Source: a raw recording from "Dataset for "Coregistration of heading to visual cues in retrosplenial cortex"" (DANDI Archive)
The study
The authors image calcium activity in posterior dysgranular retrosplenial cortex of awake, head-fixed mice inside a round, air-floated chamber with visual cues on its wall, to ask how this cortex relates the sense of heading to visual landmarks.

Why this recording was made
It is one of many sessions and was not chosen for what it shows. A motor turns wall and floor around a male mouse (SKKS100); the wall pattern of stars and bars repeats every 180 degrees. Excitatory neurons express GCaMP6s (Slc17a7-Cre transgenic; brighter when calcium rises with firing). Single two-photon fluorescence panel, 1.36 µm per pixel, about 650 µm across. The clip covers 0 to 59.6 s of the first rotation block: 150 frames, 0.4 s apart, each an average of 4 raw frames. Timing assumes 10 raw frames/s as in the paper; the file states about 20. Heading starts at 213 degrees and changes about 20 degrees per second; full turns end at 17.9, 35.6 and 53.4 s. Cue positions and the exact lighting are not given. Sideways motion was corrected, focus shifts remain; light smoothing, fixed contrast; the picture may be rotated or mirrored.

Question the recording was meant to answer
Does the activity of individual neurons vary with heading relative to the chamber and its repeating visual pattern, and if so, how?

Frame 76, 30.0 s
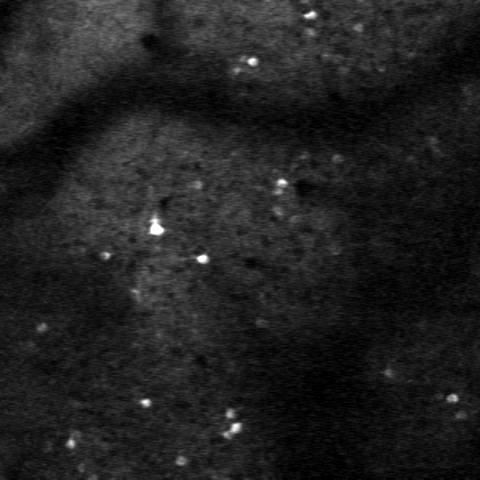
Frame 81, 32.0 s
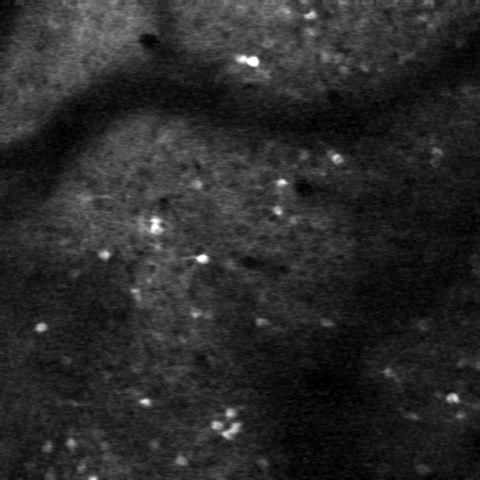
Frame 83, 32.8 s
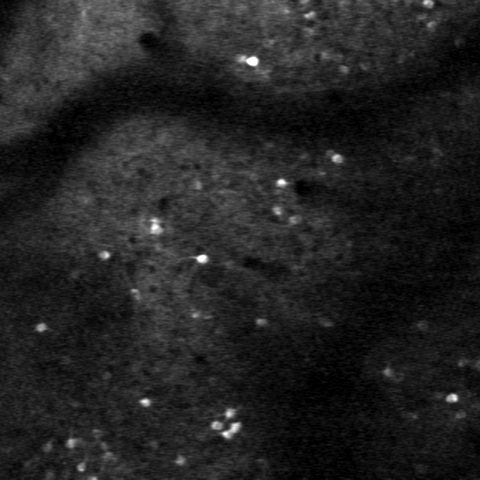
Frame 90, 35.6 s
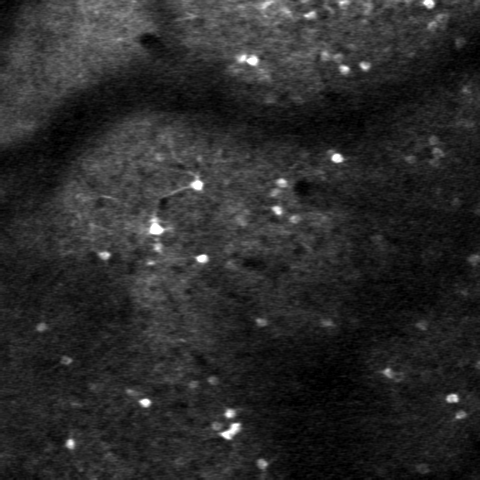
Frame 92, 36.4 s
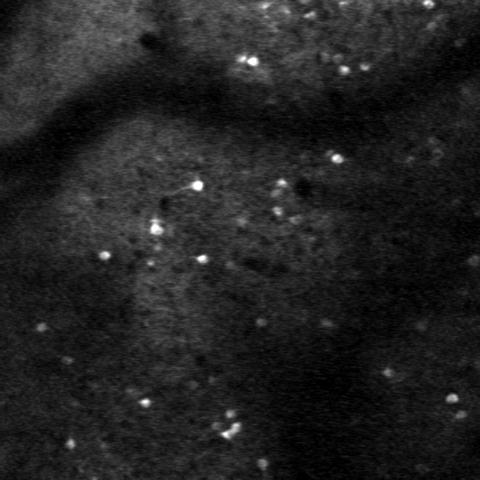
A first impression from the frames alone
One neuron may have two separate low states within long, heading-independent plateaus. Seen: the soma is very bright through turn one, declines from about 26 s, stays faint in place to 35.2 s and returns within 0.4 s. It dims again by 40.8 to 42.4 s and is very bright by 44 s. The notes put most of the second dip down to focus. However, the deep excursion at 4.4 to 4.8 s looks like a similar depth: the upright cell is a compact spot, bodies appear on the same side and the small vessel is elongated. There the soma stayed very bright, whereas at 41.6 to 42.4 s it is dim. Inference: both dips may be real pauses in sustained firing, one of roughly 8 s and one of a few seconds, at different headings. Persistent activity that ignores heading is not what a simple heading or landmark code predicts.

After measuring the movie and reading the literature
Bright neuron dims twice; heading link untested
One very bright retrosplenial neuron really dims twice in a minute, at different headings and not mainly because of focus, but its steady-looking bright periods are an effect of overexposure, and three turns are too few to prove that it ignores heading.

Two needed tests come first. Behaviour (running, pupil) and unclipped traces over the whole session could not be examined, so the cause of the pauses is untested. The test for heading is weak: with tuning added artificially, it found a strong narrow peak in 30 of 40 trials and a broad one in 20 of 40, and missed weaker tuning.

What is seen is one neuron, dimming twice. It stays in place and falls from a clipped ceiling near 4,700 to about 1,400 at 28-35.2 s, then returns in one 0.4 s frame. It fades again from about 37 s to 2,333 at 41.6-43.2 s and is bright by 44 s.

Focus does not explain the first dip: in 6 of 6 sampled frames the best depth-matched frames are all bright, and the whole spell matches the bright plane as well as bright frames match each other. In the second, the fall precedes the focus excursion, but the floor coincides with it, when three of five other bodies also lose 40-65%. So that floor is partly focus. The first reader's comparison with 4.4 s is only a partial match.

The plateaus are not established. On average 68% of the core pixels are clipped. The rim, 0.9% clipped, varies threefold at a still plane, as overlapping bursts would. Firing itself is inferred. The fixed contrast and clipping can therefore produce the plateau look. Averaging four raw frames blurs the rise to 0.4 s but cannot make dips of seconds; uncorrected axial shift could, and deepens the second. A 60 s excerpt gives only three turns, which limits the heading claim, and timing depends on the assumed 10 frames/s.

Independence from heading is consistent with the data (turn-to-turn r about -0.1) but unproven; one vector test gave p 0.07. Against a private event, at 35.6 s 23 of 68 bodies rise and none fall, so the first recovery joins a shared event, perhaps movement; the second does not.

Similar slow bodies are rare: 18 of 329 over six movies, 14 with a depth-matched low spell, 9 with all spells matched. The probable same neuron in rec_16005707 never pauses in a minute, so the dips repeat in 0 of 1 testable movies.

The nearest opened paper is the source (14.2% of cells heading selective); PMC7438634 shows running modulates this cortex. What remains new is a description of one cell. I rate it low.

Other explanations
1. Focus as main cause. Against: matched frames bright; dip 2 falls before its excursion. For: floor of dip 2; texture may miss a small axial shift, and an index shifts slightly at 35.6 s. About 0.04 for dip 1, 0.12 for dip 2.
2. Heading or landmark tuning. Against: turn-to-turn r core -0.11, rim -0.10 (p 0.61, 0.53); dips at 47-208 and 312-0 deg. For: core one-fold vector p 0.07, nearly significant; in a positive control with injected tuning, a peak of 3 rim SD was found in 30/40 (narrow) or 20/40 (broad) trials and 1.5 SD in 2-3/40, so weaker tuning would be missed. About 0.2.
3. Movement or arousal drive. For: 23 of 68 bodies rise and none fall at 35.6 s; several rim peaks follow focus excursions. Against: 44.0 s recovery not shared (6 up, 15 down); excursion link weak (max r 0.21, circular p 0.08; 0.05 in rec_16005707). Not testable without behaviour. About 0.4, compatible with the best explanation.
4. Two-state neuron. Against: graded falls, varying rim. About 0.06.
5. Unhealthy or indicator-overloaded cell. For: filled-looking bright soma. Against: it dims and recovers. Not directly tested. About 0.1.

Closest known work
Nearest opened: PMC10082791 (in part): same recordings, most cells not heading selective; does not single out slow on/off cells in the passages read. PMC7438634 (opened, passages): RSC excitatory neurons facilitated or suppressed by running, with behaviour measured, which is missing here. PMC8060029 (opened, passages): GCaMP6s signal grows and decay lengthens with spike number; visual cortex. PMC5604087 (abstract only): abnormal synchronous events in GCaMP6 lines; not one cell. PMC8233040 (abstract only): low-rheobase granular RSC cells. Hyperexcitable RSC cells with persistent firing: recalled, not found by search, a lead only. Left as new: only this neuron's two depth-checked falls, a single-cell description.

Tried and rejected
Dendrite brightness: too noisy. Whole-field texture components alone: mixed with drift. Linking rim rises to focus excursions: weak. Tuning screen: 6 of 329 bodies at p<0.01, about the 3.3 expected by chance, and the positive control shows low power, so no claim that untuned cells are common. Slow-body screen: 4 of 18 had no depth-matched low spell and are dropped. Rec_16005710 shows a different field.

